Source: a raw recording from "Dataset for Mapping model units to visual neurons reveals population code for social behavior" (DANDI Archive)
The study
The authors ask how the types of lobula columnar (LC) neurons, which carry visual signals from the optic lobe to the central brain, together encode the sight of a female and guide the courtship of male Drosophila. They combine silencing of LC types, a neural network model and calcium imaging.

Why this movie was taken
It is one of many recordings from five types (LC6, LC11, LC12, LC15, LC17), made to measure their visual responses; the file does not name its type. A head-fixed male, 4-7 days old, stands on an air-supported ball; a screen on his right shows moving spots and an animated female. Axon terminals of one LC type in a right-hemisphere optic glomerulus carry GCaMP6f, brighter when calcium rises. Single-plane two-photon imaging. Left: fluorescence, fixed contrast. Right: smoothed rise above each pixel's 25th percentile in the clip. 200 frames, 0.3 s apart, 0-59.7 s of an excerpt from a longer session; each averages 15 raw frames. Sideways motion was corrected, with mirrored edges; depth motion and bleaching were not. Speckle is photon noise. Scale and stimulus times are not recorded; the clip was not chosen for its content and may be uneventful.

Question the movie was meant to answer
Does calcium in these terminals change during the visual session, and if so when and where?

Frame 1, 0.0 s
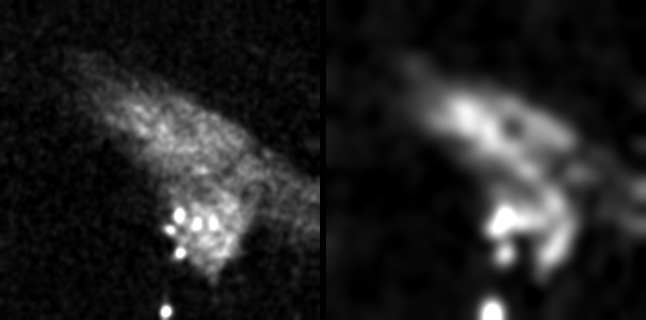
Lobula columnar neurons of one type are delivering visual signals to the central brain here. Each neuron's dendrites sample a small patch of visual space in the lobula, and its axon joins those of its siblings in a single optic glomerulus. There, spikes open voltage-gated calcium channels in the terminals and the calcium drives transmitter release, so GCaMP6f reports roughly what the population passes to its downstream partners. Known LC types prefer features such as small moving objects or looming. The experiment asks how this type responds to spots and an animated female, cues that could guide a male's pursuit and song.

The packed terminals form an elongated, tapering neuropil with a lower lobe, and a dimmer extension at one side is probably the incoming axon bundle. Much of the neuropil already sits above its own lower-quartile level, most strongly along the elongated part and the edge of the lower lobe. The terminals may therefore be in, or coming down from, a visual response that began before the clip, although later bleaching or a depth shift could also make this first frame look high. The few intense puncta could be GCaMP-rich swellings or autofluorescent bodies; their apparent rise is weak evidence, since slight movement in depth changes them strongly.

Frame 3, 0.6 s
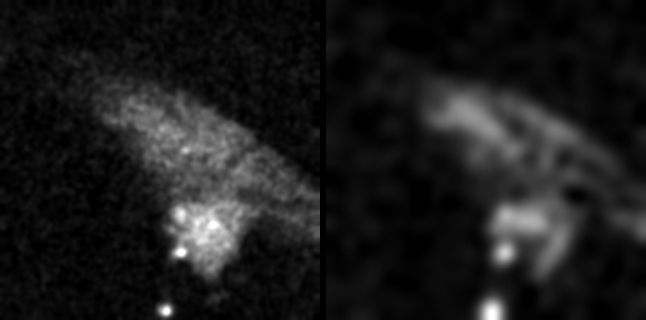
The terminals' elevated signal falls over this half second, but a shift of the imaged plane probably contributes alongside any real calcium decline. The rise shrinks in the elongated part and along the edge of the lower lobe, and is weaker already at 0.3 s. If spiking had stopped, pumps and exchangers would clear calcium from the terminals, and GCaMP6f typically fades over a few tenths of a second, so the speed fits a response ending.

Other changes fit calcium less well. Several puncta in the lower lobe dim sharply or disappear, the tapering tip fades, and a dark gap opens between the lobe and the presumed axon bundle, while the lobe's interior stays bright and the rise extends farther along the bundle's upper edge. Tissue moving in depth, perhaps as the fly moved, would replace one set of terminals with another in this way. The fall is therefore only tentative evidence of an ending visual response.

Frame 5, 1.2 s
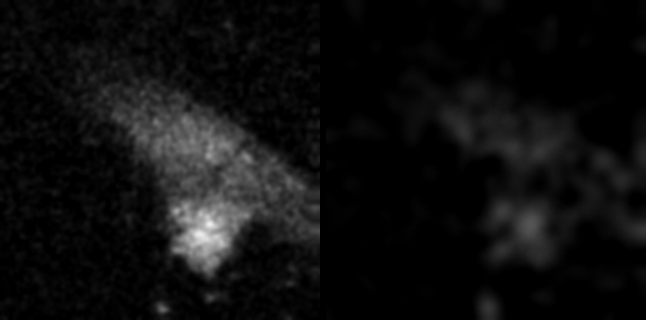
The terminals' elevated signal keeps falling, to about two-thirds of its starting level in the elongated part, while the lobe's interior loses less than a tenth. The rise weakens across the elongated part and lobe edge by 0.9 s and leaves only a faint remnant, centred in the lobe, by 1.2 s. A calcium decline shared by the whole population would be expected to lower the lobe too, because axons of most LC types show no detectable retinotopic order within their glomerulus (PMC5293491).

Depth motion explains this uneven fall better. The punctum on the lobe's edge disappears, the isolated one beyond the lobe dims alongside the neuropil, the lobe narrows, and the gap beside the presumed axon bundle fills in. The tissue is probably settling into another plane.

A separate change begins here: between 0.9 and 1.2 s the whole field darkens, including places without tissue. Less light is probably reaching the detector from the fly's screen, which would accompany a darker stimulus. This accounts for up to a quarter of the elongated part's last apparent drop, so calcium there has fallen less than it seems. The lobe stays the brightest region, probably because it holds denser terminals, more GCaMP6f or higher resting calcium.

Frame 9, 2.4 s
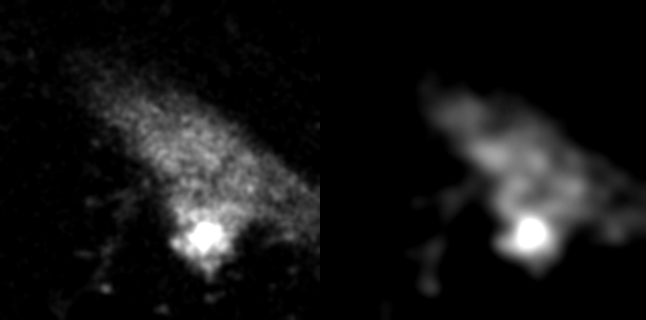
Calcium probably climbs in the terminals over this second, starting in the lower lobe, while the surroundings grow steadily darker. The lobe gains about 10% by 1.5 s and 25% by 1.8 s, in two spots, and by 2.4 s it has one intense core and is up by a third. The elongated part follows roughly half a second later and reaches a similar fractional gain. Up to 2.1 s the neuropil keeps its outline, so calcium entering through voltage-gated channels during renewed spiking explains this better than the earlier changes.

The darkening covers areas without tissue, so it is probably a loss of screen light. It would lower the apparent fluorescence, so it cannot create the rise and slightly hides it. A growing dark object is one possible cause, which makes a visual trigger more than a guess, although the stimulus itself is not recorded. The lobe's lead suggests that some axons are driven earlier or end mainly there.

By 2.4 s faint, beaded processes appear beside the neuropil and one lobe spot is lost. Fine neurites have either moved into the plane or gained calcium themselves, so depth motion may inflate the last step.

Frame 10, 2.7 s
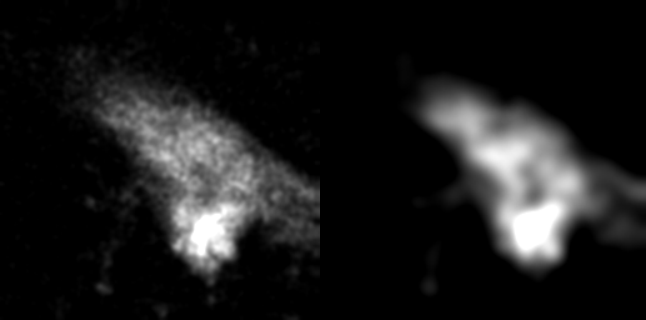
The calcium rise probably now involves most of the terminals, just as the field reaches its darkest. Within 0.3 s the elongated part climbs by more than a fifth, from its tapering end down to the lower lobe, and the lobe's intense core broadens toward the presumed axon bundle, its mean rising only a little further. Continued spiking would let calcium accumulate, or more LC neurons may be joining as a dark stimulus reaches their receptive fields; single axons cannot be resolved to separate these.

The broad rise persists while the fine neurites beside it fade. The tapering end brightens in the same step, so a shift of plane probably adds to the elongated part's jump, but the lobe's climb began earlier within a steady outline. This strengthens the case for real calcium entry.

The rise remains uneven: it is strongest in the lobe, forms bands along the elongated part and leaves a weaker pocket just above the lobe. Driven axons may be unevenly distributed, or terminal density and GCaMP6f level may differ. The presumed axon bundle rises only faintly along its edge.

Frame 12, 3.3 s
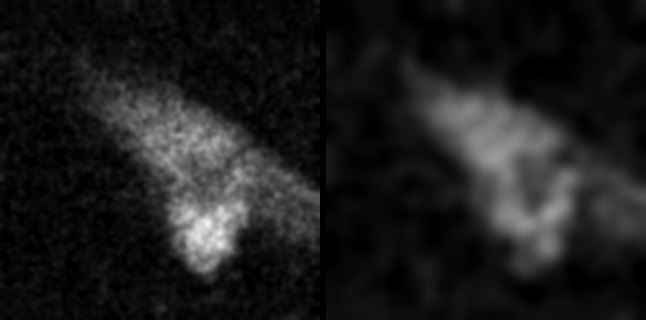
The terminals' calcium probably clears as the light returns, ending the rise that began near 1.5 s. The surroundings begin to brighten at 3.0 s and regain their earlier level at 3.3 s. The lobe's intense core shrinks by 3.0 s and is gone by 3.3 s, and about half of the rise is lost between those two frames in both the lobe and the elongated part. If spiking slackens when a dark stimulus leaves the screen, less calcium enters and pumps lower it; a drop over a few tenths of a second is plausible for GCaMP6f.

The lobe led the rise, but the two regions now fall together, as a shared drive ending would predict. The returning light adds to the apparent fluorescence, so it hides part of the fall rather than causing it.

Depth motion also contributes: a dark seam appears beside the presumed axon bundle, the fine neurites vanish, and the lobe's rise becomes a V-shaped rim around a wider weak pocket. Rise and fall nevertheless match the darkening closely, so a response to the screen is now the best explanation.

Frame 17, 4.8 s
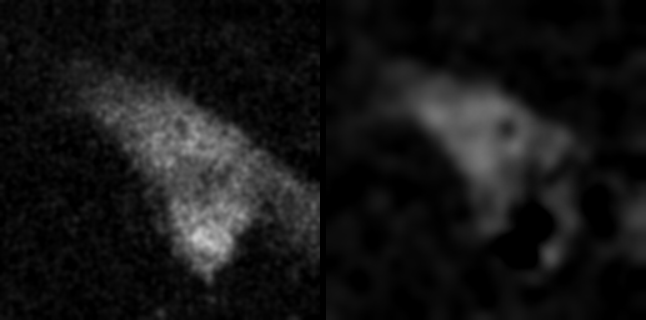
The lobe's terminals lose the rest of their rise, while the elongated part levels off moderately above its low level, fading only slightly from 3.6 to 4.8 s. Both fell together as the light returned, so the plateau is a separate state. GCaMP6f usually fades faster than this, so the elongated part's terminals may still be receiving some spike-driven calcium, but a shifted plane is the more likely reason that their signal stays up.

The lobe's loss is patchy. A spot without any rise appears near its tip at 3.6 s, then spreads through much of the interior by 4.8 s, leaving a weak strip along the side facing the presumed axon bundle. Calcium clearance could lower these terminals to rest, but the lobe also dims and changes texture, and the elongated part broadens while its tapering end stays bright. Denser terminals have probably moved out of focus, so this is weak evidence for inhibition or unusually low calcium.

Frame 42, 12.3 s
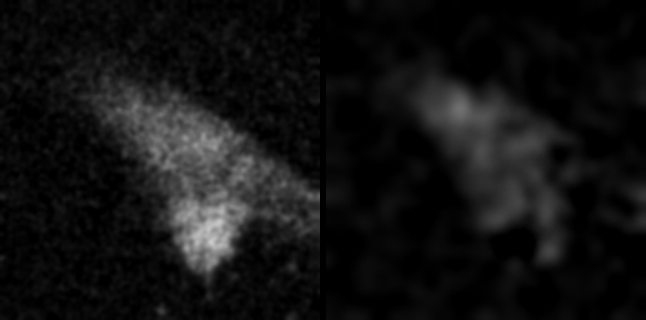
The glomerulus probably shifts away from and back to the earlier depth, with a brief calcium pulse added on the return. The elongated part stays raised until about 6.6 s, drops by 7.2-7.5 s and is nearly flat at 8.4 and 9.9 s. At 10.8 s it jumps by a fifth in one 0.3 s step, together with the lobe's side facing the presumed axon bundle, and it has partly faded by 12.3 s.

The second rise brings back the spatial pattern of 4.8 s: a spot without rise appears again near the lobe's tip, having filled in while the rest was quiet. Terminals that had simply cleared their calcium should not recover as their neighbours fall. I therefore correct my 4.8 s suggestion of clearance there: the tissue is probably moving repeatedly between two depths, perhaps with the fly's movements, and this alone could raise the elongated part.

The lobe itself is the exception. Its mean brightens by about 15% at 10.8 s and is back by 11.4-11.7 s, although at 4.8 s this depth had dimmed it. A short burst of spiking is a reasonable explanation. The surrounding light holds steady, so nothing links this pulse to a darkening of the screen.

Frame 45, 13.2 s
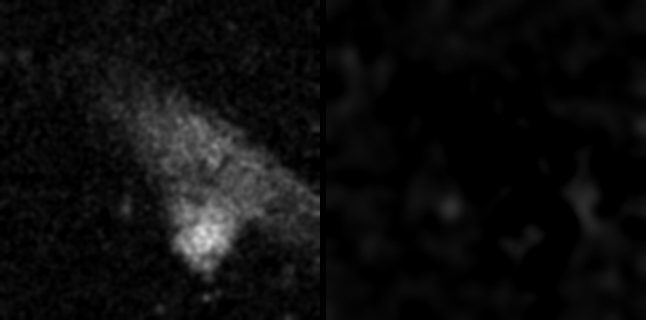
The elongated part's terminals return to their low level, but the glomerulus is changing depth at the same time, so this fall says little about calcium. The elongated part loses most of its rise by 12.6 s and the rest by 12.9 s, and keeps dimming to 13.2 s. Pumps clearing calcium after LC spiking stops could work at this pace, but the lobe's interior hardly changes over the same time, as a change of plane would allow.

The spot without rise near the lobe's tip fills in by 12.6 s as its neighbours fall, repeating the earlier opposition. By 13.2 s the tapering end has faded, a punctum has appeared beside the lobe, and a weak rise lies in the gap toward the presumed axon bundle. Nearly the whole neuropil is now at or below its lower quartile, which need not mean inhibition: depth shift could take it there, and the lobe stays bright.

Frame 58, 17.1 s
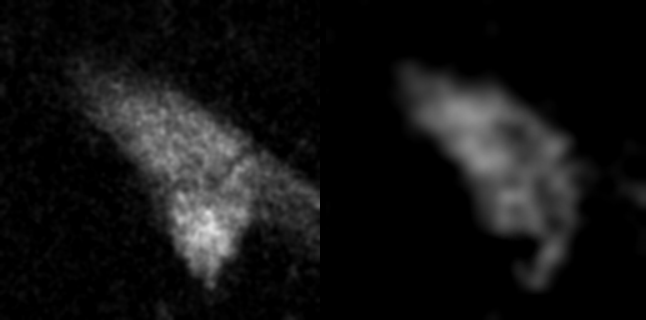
The LC terminals stay quiet for more than 3 s, then their signal jumps across nearly the whole neuropil between 16.5 and 17.1 s, after the surroundings begin to darken at 16.2 s. The surroundings fall to about half their level by 16.8 s, as they did before the rise at 1.5 s. The screen has probably dimmed again, and the loss of light works against the apparent rise.

The first step is mostly anatomy. At 16.8 s the elongated part brightens by a third while the lobe's interior dims, the lobe lengthens, the tapering end extends, a seam opens beside the presumed axon bundle, and the puncta beside and below the lobe vanish. The tissue has probably switched back to the depth seen at 4.8 and 11.1 s; the fly may have moved in reaction to the stimulus, though that is a guess.

The next step fits calcium better. By 17.1 s the lobe's interior gains about a fifth and the elongated part climbs further, with much the same outline. Spiking that opens calcium channels in the terminals could load them this fast. A faint lift in the lobe around 15.0 s leaves its outline intact, but it is too weak to call a response.

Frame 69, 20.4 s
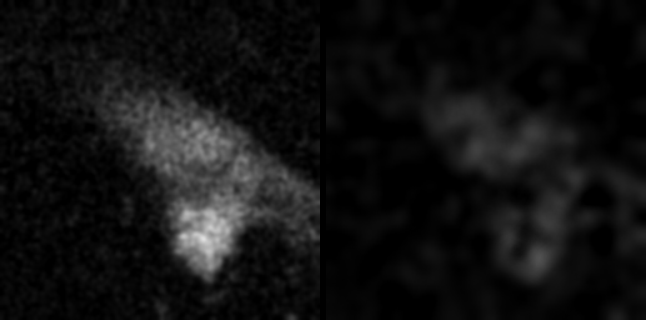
The LC terminals probably carry a second calcium response, which peaks at 17.4-17.7 s while the field is dark and drops when the light returns at 18.0 s. The lobe's interior climbs to more than a third above its 16.8 s level, the rise fills most of the part of the lobe that lacked it and reaches faintly into the presumed axon bundle, and the outline holds. At 18.0 s the lobe loses half of that gain in one step and the elongated part drops by about an eighth, a pace that fits slackened spiking, calcium extrusion and GCaMP6f decay.

This repeats the sequence at 1.5-3.3 s: darkening, a rise that includes the lobe's interior, and a fall as light comes back. In another recording of the dataset the glomerulus also rises during two such darkenings, whereas in two others similar darkenings bring no rise. The darkening therefore does not create the signal, and these terminals are probably answering a dark stimulus, perhaps an approaching or large object.

From 18.0 to 20.1 s the elongated part holds a plateau at the shifted depth, and the spot without rise returns near the lobe's tip by 19.2 s. Its later dimming comes as the tapering end fades and the lobe shortens, so that decline says less about calcium.

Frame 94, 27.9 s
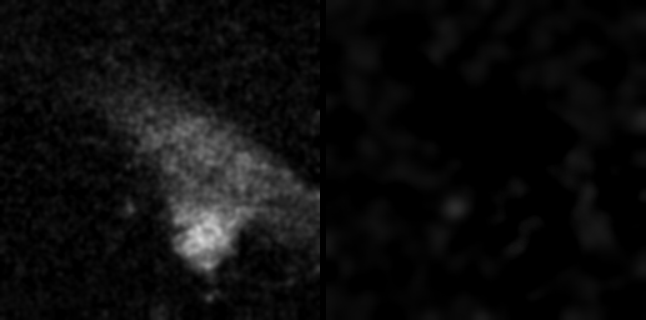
The LC terminals rest at their low calcium level for about six seconds, the longest quiet stretch so far. What remained of the third rise is gone by 21.6 s, and the elongated part then stays flat through 27.9 s. These neurons are probably firing little, perhaps because nothing they prefer is crossing their receptive fields, although stimulus timing is unknown. Patches in the lobe at 25.5 and 26.7 s are weak and change place, so they are not a clear response.

The quiet again coincides with the depth seen at 13.2 s: the punctum beside the lobe returns, the spots below its tip are visible, and a weak rise lies along the gap toward the presumed axon bundle. The neuropil's low level was therefore probably set largely at this depth, so a shift away from it can still mimic part of a rise. The lobe remains brightest without any bout, which supports denser terminals, more GCaMP6f or higher resting calcium there.

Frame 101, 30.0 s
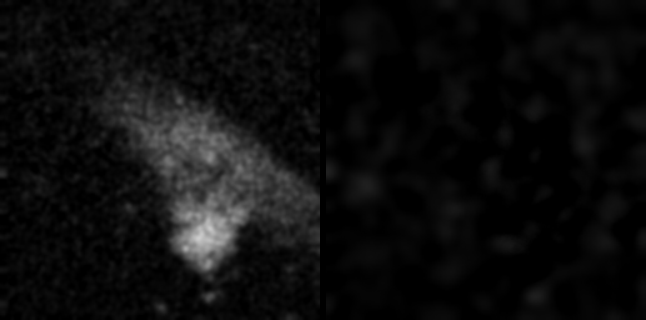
The LC terminals stay at their low calcium level, extending the quiet to more than eight seconds. The elongated part shows no rise that holds from one frame to the next, and the lobe's bright spots rearrange without a lasting gain. Any spiking is therefore too sparse or too weak to lift the population signal, though single axons could still fire unseen within the photon noise.

The tissue stays close to the same depth, with the neuropil's outline and the spots below the lobe's tip preserved. The punctum beside the lobe dims at 29.4 s, returns at 29.7 s and is almost lost at 30.0 s, when the weak rise in the gap toward the presumed axon bundle also fades. The plane is probably wavering slightly, and these small movements produce no false bout. Only larger shifts, like the one near 17 s, are likely to imitate a broad rise.

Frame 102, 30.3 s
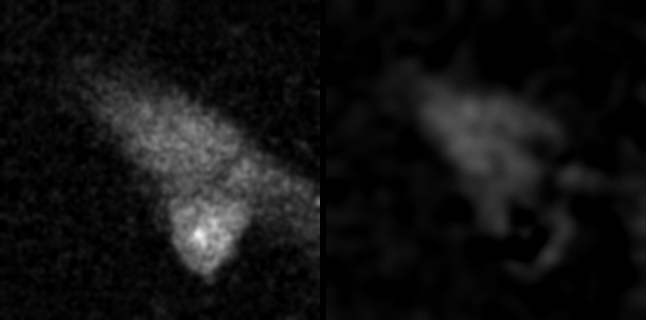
The quiet spell ends within one 0.3 s step, but the glomerulus has probably switched depth again rather than simply received a new burst of LC spiking. The elongated part rises moderately from its tapering end down to the top of the lobe. In the same step the tapering end extends, the lobe becomes longer and smoother-edged, and the spots below its tip vanish. Most of the lobe's interior shows no rise, while a rim lifts along the side facing the presumed axon bundle, much as near 4.8, 11.1 and 17.1 s.

GCaMP6f can brighten this fast, so calcium entry may add to the step, and the fly could be moving as a stimulus appears. The rise is uneven and gives no evidence of calcium on its own. A further climb and decay with this outline held steady, as around 17.7 s, would be better evidence of a response.

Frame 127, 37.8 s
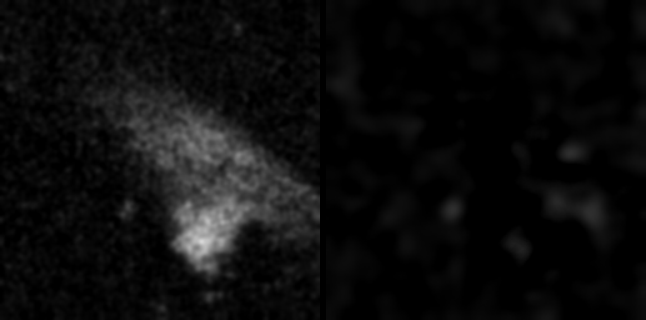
The LC terminals return to their low calcium level after a rise that fades, recovers and fades again, but depth motion probably explains most of this. The elongated part weakens by 30.6-31.5 s, climbs back to about its 30.3 s level at 32.4-32.7 s, and is nearly flat by 34.2 s. The anatomy follows: spots below the lobe's tip appear as the signal falls, largely vanish at 32.7 s as the raised rim and smooth lobe edge return, then reappear. The rise therefore fails the test I set of climbing and decaying within a steady outline.

Some spiking may still have added a little calcium near 33.0 s, since the lobe's interior ends about a tenth brighter than at 30.3 s. The gain is small, however, and the elongated part's rise was strongest along one edge near the tapering end, where a small shift would also bring in new terminals. The surrounding light stays steady, unlike at the two broad rises.

From 34.2 s the population stays quiet. By 37.8 s the punctum beside the lobe is back, so the plane has probably drifted to the depth seen at 13.2 s.

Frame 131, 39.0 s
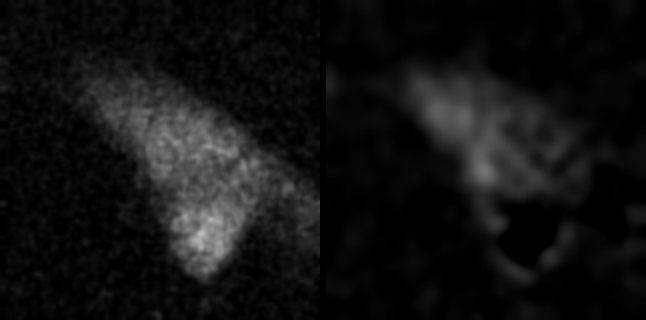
The glomerulus has probably jumped in depth again, so this step is weak evidence for renewed LC spiking. The terminals stay at their low level through 38.7 s, then the elongated part rises within one 0.3 s step, most along the edge that runs from the tapering end down to the top of the lobe. In the same step the tapering end extends, the lobe grows longer and smoother-edged, and the spots below its tip vanish, as at 30.3 s.

The lobe's interior dims while a thin rim lifts around its sides and tip. A wider cross-section of the lobe would produce such a rim, whereas calcium entering the whole population should also raise the interior, as it did near 17.7 s. Calcium could still be adding to the elongated part's rise.

The punctum beside the lobe is already lost by 38.4 s, so a small drift probably preceded the jump. Sudden movements of the fly, perhaps of its proboscis or legs, could drive such jumps, but its behaviour is not shown.

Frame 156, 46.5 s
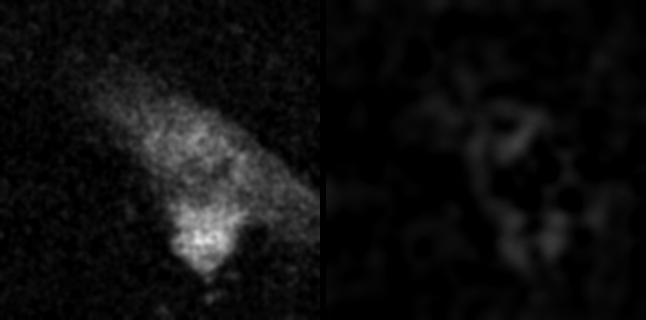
The elongated part's terminals stay raised for almost three seconds and then fall to their low level, but the fall is probably another depth shift rather than calcium clearing. After 39.3 s the raised edge weakens and the rise becomes more even along the elongated part, while the lobe's rim largely breaks up and its interior gradually recovers. The elongated part is still up at 41.4 and 41.7 s, then drops by more than a tenth in one step at 42.0 s. In that same step the punctum beside the lobe and the spots below its tip come back and the tapering end fades. A fall this closely matched to the anatomy gives no separate evidence of spiking that stopped, although some calcium may have been present.

The surrounding light stays steady throughout, unlike during the broad rises near 2.7 and 17.7 s.

The population then stays quiet through 45.3 s, apart from a slight lift near 43.5-43.8 s. At 46.5 s weak strips rise along both sides of the lobe and within the elongated part, with the outline nearly unchanged. Sparse firing could begin this way, but the strips are too faint to call a response.

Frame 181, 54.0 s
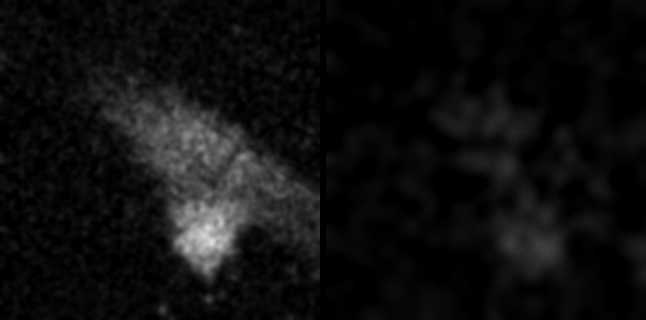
The elongated part's terminals rise again and return near their low level, but the glomerulus has probably repeated its depth shift, with any LC spiking added on top. By 47.7 s the elongated part is clearly up, while the lobe's interior loses its rise, the lobe looks longer and smoother, and a rim lifts along its side facing the presumed axon bundle. At 48.9 s that pattern persists, with the rise now strongest toward the tapering end. By 50.4 s it has mostly faded, just as the lobe's interior recovers and the spots below its tip become clearer. Calcium clearance could lower the elongated part this fast, but would not brighten the lobe.

The strips at 46.5 s do not grow into this rise, so they were probably not early firing. From 51.6 s the population stays quiet. The weak lift in the lobe at 54.0 s resembles earlier fluctuations and is not a clear response.

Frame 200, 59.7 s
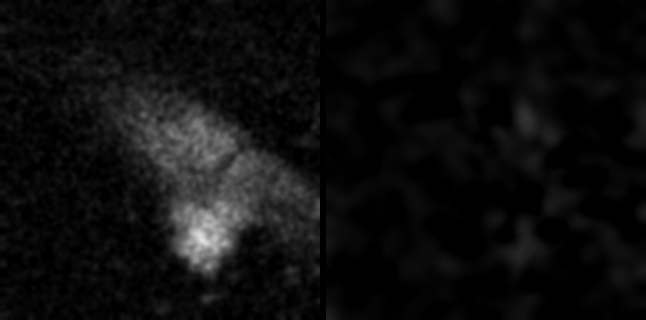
The LC terminals stay near their low calcium level to the end of the clip, so this population is probably firing little. The glomerulus also holds nearly the same depth: the lobe keeps its flared shape and the faint spots below its tip remain. A weak rise recurs near the lobe's tip from 54.9 to 57.9 s, but it is small enough to be noise or slight movement as easily as a few active axons.

From 58.2 to 58.8 s a faint rise covers the lobe and then the elongated part, and it is mostly gone by 59.7 s. The lobe's interior gains about a tenth at 58.2 s, for one frame. Lifting the interior together with the elongated part is unlike the depth jumps, so a brief, weak calcium rise is possible, though little stronger than earlier fluctuations.

Across the minute, the best evidence for spike-driven calcium remains the broad rises near 2.7 and 17.7 s. Both built up while the field was dark and fell as its light returned, so they are probably responses to something dark on the screen. Most other rises follow depth shifts with steady light, and no change can be tied to the female.

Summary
LC neurons collect visual features in the lobula and send axons to one optic glomerulus, where spikes admit calcium that drives transmitter release onto central-brain partners. GCaMP6f here reports that population's output. The terminals start elevated and fall by 1.2 s, largely as the plane changes. Calcium then probably rises from 1.5 s, first in the lower lobe, spreads through most of the neuropil by 2.7 s and falls by 3.3-3.6 s. A second broad rise builds in the lobe from 17.1 s, peaks at 17.4-17.7 s and drops at 18.0 s. During both, the whole field, tissue or not, darkens (1.2-3.0 and 16.2-17.7 s), probably because the fly's screen dims, and the signal falls as light returns. A brief lobe pulse at 10.8 s has no such darkening. The other rises (plateau to about 6.6 s, 10.8-12.3, 30.3-33, 39.0-41.7 and 47.1-50 s) mainly favour the elongated part and follow repeated depth shifts. Otherwise the population stays near its low level.

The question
Yes, probably: calcium in these terminals changes at 1.5-3.3 s, throughout the neuropil but earliest in the lobe, and at 17.1-18.0 s, most clearly in the lobe, where depth shifts alone leave the signal unchanged or dimmer. The lobe rises by about 40% and 37%. Both rises coincide with the two marked darkenings of the clip, so they are probably responses to a dark, perhaps large or approaching, stimulus. In other recordings, similar darkenings brought rises in one glomerulus and none in two others, as expected if LC types differ. The steps at 30.3, 39.0 and 47.1-47.7 s, and the fall at 42.0 s, match changes in anatomy and are not good evidence for calcium; the 10.8 s step may include a brief pulse. Stimulus identity is not recorded, so the responses cannot be assigned to a particular spot or to the female, and the type's preference remains open.

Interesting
1. The two broad rises follow darkening by roughly 0.3-0.9 s and end with it. I am confident of the coincidence and fairly confident that it reflects the screen. If the stimulus was a dark looming disk, LC6 would suit and LC11 would be unlikely, since LC6 responds to looming and LC11 does not (PMC5293491); glomeruli of LC12 and LC17 also respond to looming (PMC9651947). Matching the stimulus log to the detector background would test it.

2. The lobe leads the first rise by about half a second, yet both regions fall together. Subsets of LC axons might be driven at different times. Confidence is low, because a depth shift added to the elongated part's climb in both events. Volumetric imaging with a red structural marker, while mapping receptive fields, would test it. The same marker could show whether denser terminals explain why the lobe stays brightest at rest.

3. Outside the darkenings, the elongated part brightens as a punctum beside the lobe disappears (correlation -0.88), so its rises mostly report displacement. One displacement, at 16.8 s, came 0.6 s after a darkening began; the fly may have reacted to the stimulus, but that is a guess. Filming the fly while imaging calcium and a red marker in volume, including in darkness, would separate movement from modulation of these terminals.

